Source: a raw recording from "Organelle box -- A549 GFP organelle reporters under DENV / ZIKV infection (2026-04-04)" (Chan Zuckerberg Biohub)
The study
Live A549 human lung adenocarcinoma cells, each well carrying one GFP-tagged organelle marker, are filmed in 3D on a spinning-disk confocal under three conditions: uninfected, Dengue virus or Zika virus. For this marker there is one well per condition and nine fields per well.

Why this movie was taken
It is one field of many in a systematic collection and was not chosen for what it shows, so it may be uneventful. This is the Zika well, C6. Left panel: GFP-tagged RPL36, a marker for ribosomes, as a maximum projection that may not span the cells' whole depth (gamma 0.7; the brightest parts can saturate). Right panel: label-free phase of the same field, one plane. Scale 0.352 µm per pixel. There are only 5 frames, at 0, 6, 12, 18 and 24 h after the first; filming began a few hours after virus was added, dose not given. No channel reports which cells are infected. Cells can move, divide or detach unseen between frames. Bleaching, drift and focus are not corrected. Uninfected (C4) and Dengue (C5) movies share the layout and contrast.

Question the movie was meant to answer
Do the distribution or brightness of the ribosome marker, or the shape and number of the cells, change over 24 h in the Zika well, and if so how?

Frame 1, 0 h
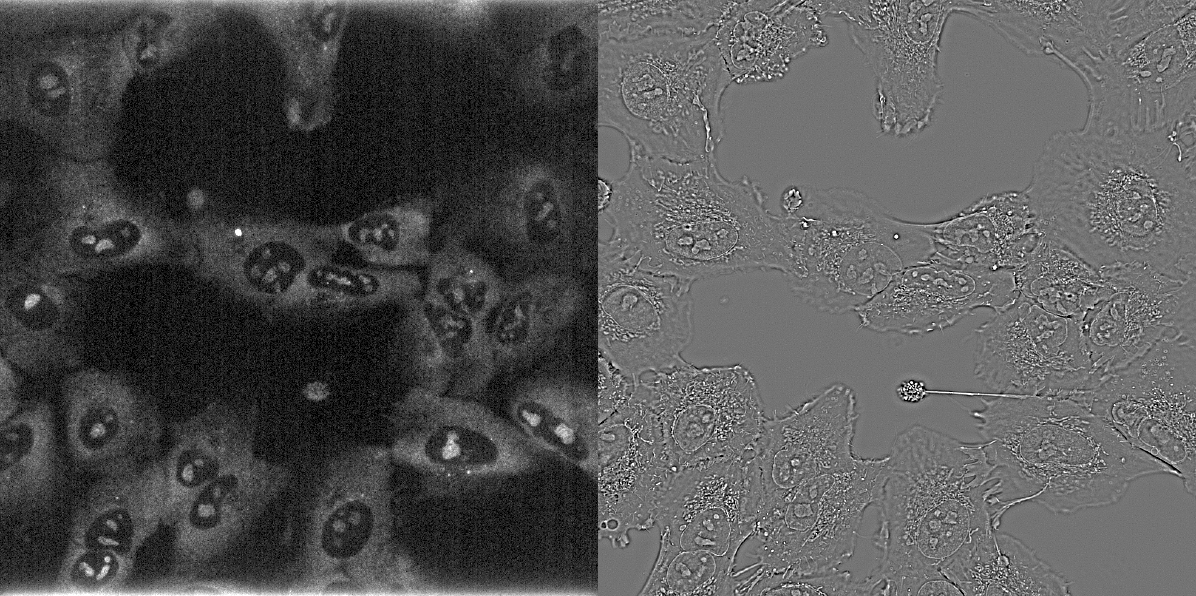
RPL36 is a protein of the large (60S) ribosomal subunit, so this reporter follows ribosomes through their life. The protein is made in the cytoplasm, imported into the nucleus, assembled with rRNA into pre-60S particles in the nucleolus, then exported to translate mRNA. These A549 cells show that route at steady state: nucleoli are bright, the surrounding nucleoplasm is dark, and the cytoplasm carries a diffuse signal, too fine to resolve single ribosomes. Nucleoli vary from a few compact bodies to elongated, lobed chains, and marker level differs between cells, probably reflecting expression and cell thickness. The few small cytoplasmic puncta are of unknown nature.

Zika needs these ribosomes because its RNA genome is translated at the ER, and in other work infection remodels perinuclear ER, represses host translation and can kill cells. The experiment asks whether ribosome distribution, nucleoli or cell survival change as a result.

For now the layer looks healthy: cells are flat and spread, with granular cytoplasm and broad or ruffled edges bordering open gaps. Most nuclei are smooth ovals, but a few are already pinched or notched, so irregular nuclei belong to the starting population. Two rounded bodies, 7 to 10 µm across, one tethered by a thin, straight strand, both carry RPL36 and are probably cell fragments or dying-cell remnants; uninfected wells hold similar ones. Nothing yet distinguishes infected from uninfected cells; early infection may simply be invisible here.

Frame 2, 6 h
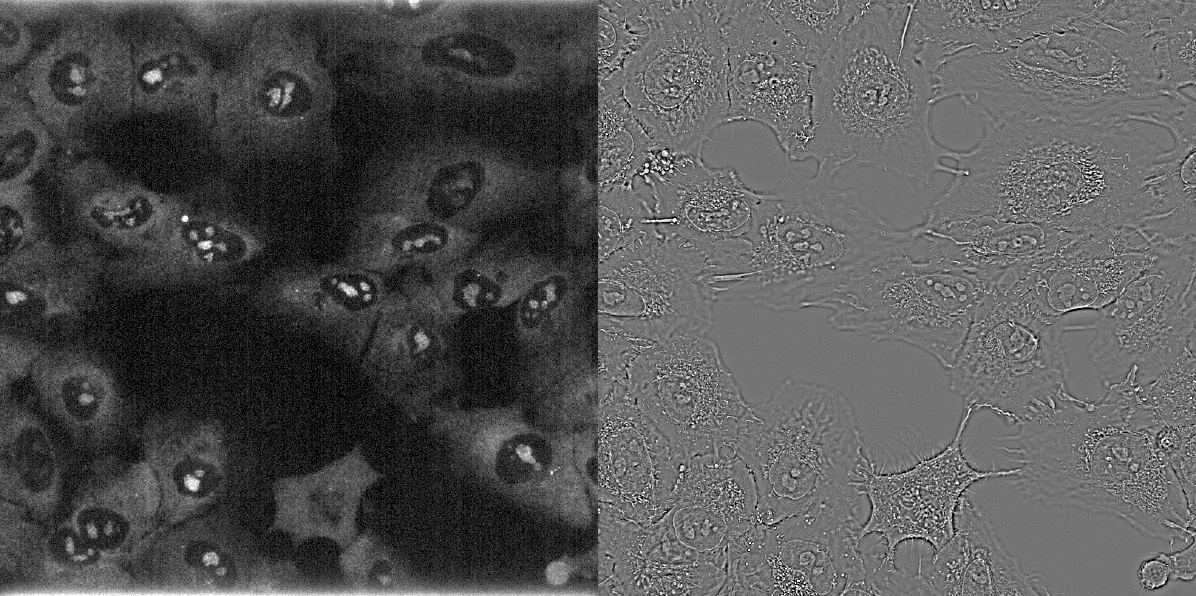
The cells are mostly alive and motile: over six hours they have moved and spread into the upper gap, leaving smaller holes between thin lamellae, with no obvious drop in cell number. Most keep the ribosome route intact, with labelled nucleoli in a dark nucleoplasm and a diffuse cytoplasmic pool. Several nucleoli look brighter and more compact, which could mean altered rRNA synthesis or particle export, but focus alone could sharpen them.

One cell at the lower gap stands apart. It has pulled in to a star shape, held by thin arms and fine fibres, and its RPL36 is nearly even, with only a faint darker centre and no bright nucleolus. Mitotic entry would explain this, since nucleoli disassemble and adhesions retract, but stress or early death is also possible, and no chromosomes are resolved. Rounded bodies near the lower right edge, one RPL36-positive, may be dying cells or fragments. None of this can yet be attributed to Zika.

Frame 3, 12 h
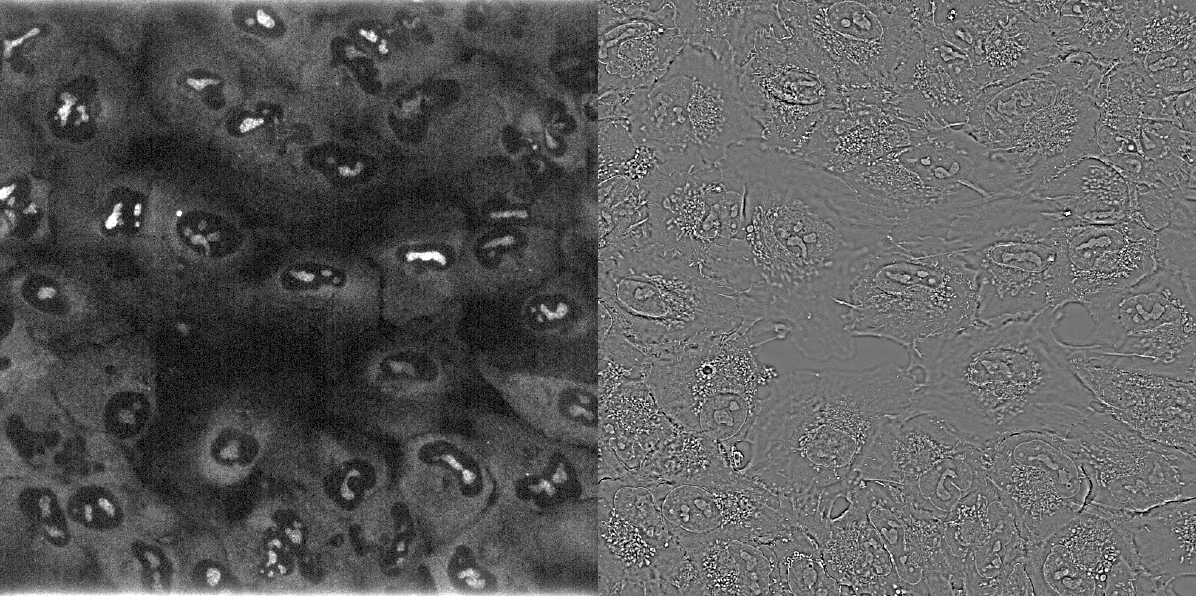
The layer is filling in rather than dying: cells have spread across nearly all of the gaps, and more nuclei are in view (mid-thirties, up from the high twenties at 6 h and low twenties at 0 h). Division, immigration or both could explain this. The star-shaped cell is no longer recognisable, and every clear nucleus nearby excludes RPL36 again, mostly around labelled nucleoli. That would fit a completed mitosis with nucleoli rebuilt, but detachment or movement remains possible.

Irregular nuclei have become easier to find. Several are bent, kidney-shaped or lobed, in one RPL36-rich cytoplasm fills the concavity, and in one cell the nuclear region is broken into a cluster of RPL36-poor lobes without a clear nucleolus. In other work Zika replication membranes gather on one side of the A549 nucleus [PMC13288479], which might bend it, but bent nuclei and clusters of small RPL36-poor lobes are just as evident in uninfected fields of these cells. Crowding, migration or imperfect nuclear reassembly after mitosis therefore explains the shapes without infection.

Ribosome biogenesis probably continues, since nucleoli are on average brighter than at 0 h and the cytoplasmic pool persists. Uninfected cells brighten similarly over the same hours, so this is not a sign of Zika; growth, focus or thickness could contribute. Many nucleoli are now elongated bars, so my 6 h suggestion of compaction does not hold as a trend.

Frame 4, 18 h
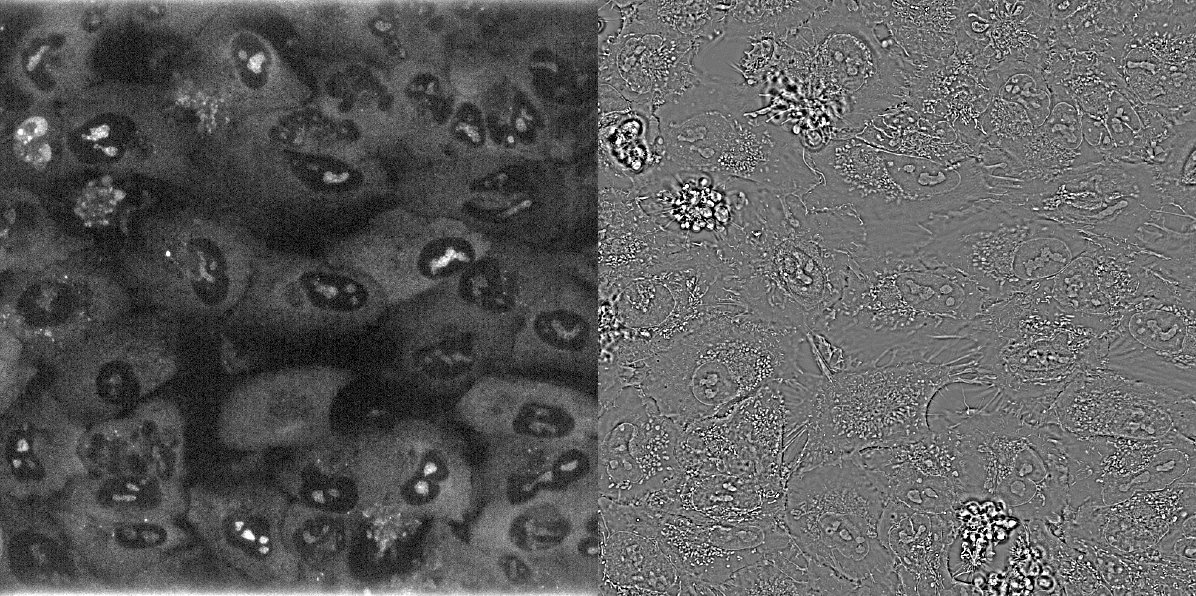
Cell death has now become prominent. Since 12 h, about six cells or groups of fragments have become clusters of refractile blebs, several of them carrying RPL36 in granules. This looks like apoptosis: the cytoskeleton contracts, the membrane blebs, and ribosomes are parcelled into fragments. Uninfected fields at the same time show no such clusters, while other Zika and Dengue fields do, so infection is the likelier cause, although these particular cells were not identified as infected and each condition has one well. Survivors have nonetheless kept the layer nearly closed, with nuclei still in the mid-thirties.

Surviving cells mostly keep nucleoli and cytoplasmic ribosomes. Nucleoli are on average fainter than at 12 h, by roughly a third, including one at the left, while others remain bright. Reduced biogenesis, focus or bleaching could explain this, and one uninfected field dims too, so it cannot be read as a viral effect. RPL36 puncta around that left-hand nucleus, beside fragments, may be engulfed debris. Lobed nuclei persist, and some cells hold clusters of RPL36-poor patches.

At the lower gap, another cell has nearly even RPL36, with a faint bar beside a slightly darker centre. Mitosis is the likelier reading, since uninfected cells show the same look, but it remains spread and no chromosomes are resolved.

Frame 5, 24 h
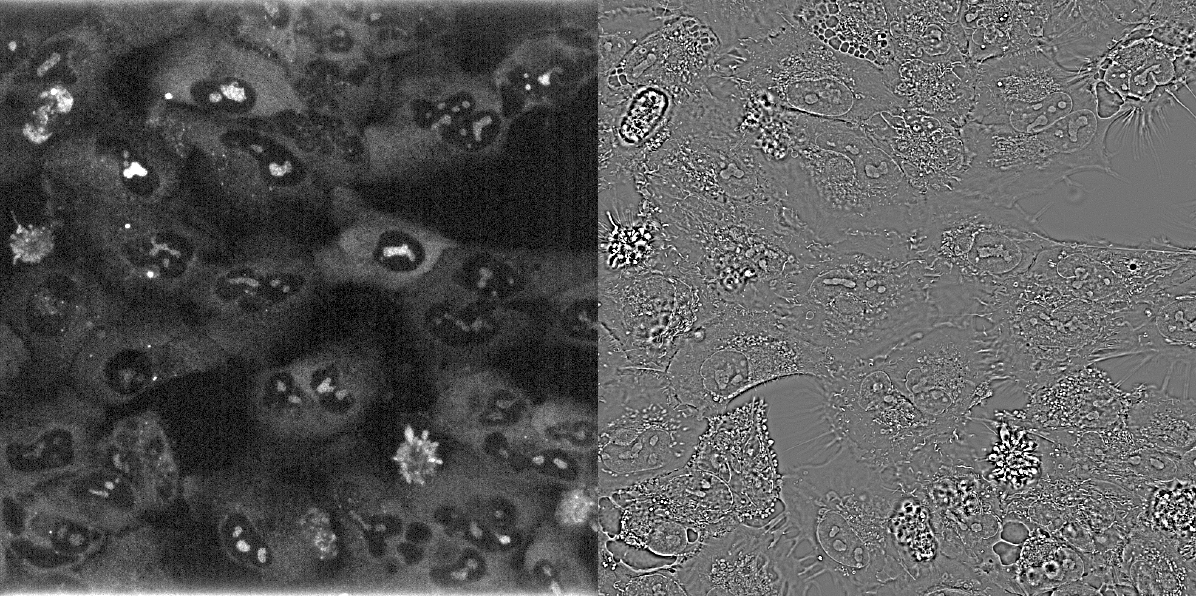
Cells are now losing the continuous layer: gaps have reopened at upper right and lower left, and neighbours have drawn back, including an upper-right cell trailing retraction fibres. Death continues: a new shrunken, spiky RPL36-bright body stands in the lower centre and another bright one at the right edge, their ribosomes condensed into the remnants. A similar body at the left edge may be one of the 18 h remnants that has moved. Nuclei in view still number in the mid-thirties, so the gaps reflect retraction at least as much as loss.

Large clear vacuoles that exclude RPL36 now fill or edge several cells, at the top, upper right and bottom. In other work Zika drives ER-derived vacuolation and paraptosis-like death [PMC9555206], so a viral effect is plausible, but swollen blebs or engulfed debris could look similar.

Uninfected fields have by now closed completely, without blebbing clusters or such vacuoles, whereas other Zika fields show death and vacuoles, and one shows retraction as well. Infection therefore probably drives these changes, though one well per condition cannot exclude a well effect.

Where the evenly labelled cell lay at 18 h, two close nuclei now exclude RPL36 and hold bright nucleoli. This favours mitosis with nucleolar reassembly, though the division was unseen.

Survivors keep the nucleolus–cytoplasm pattern, and the central cell's nucleolus remains bright, arguing against uniform loss of biogenesis. Over 24 h, cell shape and survival changed more than ribosome distribution.

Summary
RPL36 is made in the cytoplasm, assembled into large ribosomal subunits in nucleoli and exported for translation, so bright nucleoli, dark nucleoplasm and a diffuse cytoplasmic pool mark its route. Zika depends on these ribosomes, but no channel shows which cells are infected.

At 0 h the cells were flat, with open gaps between them. By 6 h they had spread, and one star-shaped cell had lost its clear nucleolar pattern. By 12 h the layer was nearly closed, more nuclei were in view, and several nuclei were bent or lobed. By 18 h several cells had become blebbing clusters carrying granular RPL36, which resembles apoptosis, and another cell had nearly even RPL36. At 24 h gaps had reopened, further shrunken RPL36-bright remnants had appeared, and some cells held clear vacuoles. Where the even cell had been, two nuclei now had bright nucleoli. Most survivors kept the nucleolus–cytoplasm pattern throughout, so no general collapse of ribosome biogenesis was visible, although translation itself was not measured.

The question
Largely answered for this field. Cell shape and survival clearly change. The cell-free area falls from about a fifth of the field at 0 h to almost none at 12–18 h, then returns to a few per cent at 24 h. Nuclei in view rise from the low twenties to the mid-thirties by 12 h and then stay there despite blebbing death (18 h), vacuoles and retraction (24 h). Net loss or gain is uncertain because cells divide unseen and cross the field edges.

RPL36 distribution changes mainly in particular cells: it evens out in one cell at 6 h and one at 18 h, probably in mitosis since uninfected cells do the same, and becomes granular or concentrated in dying cells at 18 and 24 h. In survivors nucleolar signal rises to 12 h, then dips. Uninfected fields rise similarly and one later dips, so no Zika-specific brightness trend appears; focus and bleaching are uncorrected.

Two uninfected fields closed fully by 24 h with no blebbing clusters or large vacuoles. Two other Zika fields showed death and vacuoles, one with retraction, and one Dengue field showed death with small gaps. Death, vacuolation and retraction are thus probably infection effects, but death is not specific to Zika. With one well per condition, replicate wells and an infection marker are still needed.

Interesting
1. Bent and lobed nuclei, and clusters of RPL36-poor patches, are conspicuous from 12 h. A few pinched nuclei were present at 0 h, and uninfected fields contain bent and multi-lobed nuclei too, so faulty mitosis or crowding in this cell line is the simpler explanation; replication compartments beside the nucleus could add to it. Irregular nuclei: sure; viral cause: low. Test by scoring nuclear shape with DNA and lamin stains against Zika NS3 or dsRNA in all wells.

2. The evenly labelled 18 h cell is replaced by two close nuclei that seem to share one cytoplasm at 24 h. Mitosis with nucleolar reassembly is likely; failed cytokinesis, leaving a binucleate cell, is a guess. Test with histone and membrane markers, imaged every few minutes.

3. Dying cells keep strong RPL36, and some neighbours gain puncta at 18–24 h. Condensation could concentrate ribosomes, and neighbours could engulf the debris; ribophagy or GFP aggregates are alternatives. RPL36-bright remnants: sure; engulfment: low. Test by mixing labelled and unlabelled cells, with caspase-3 and LAMP1 staining and autophagy inhibition.

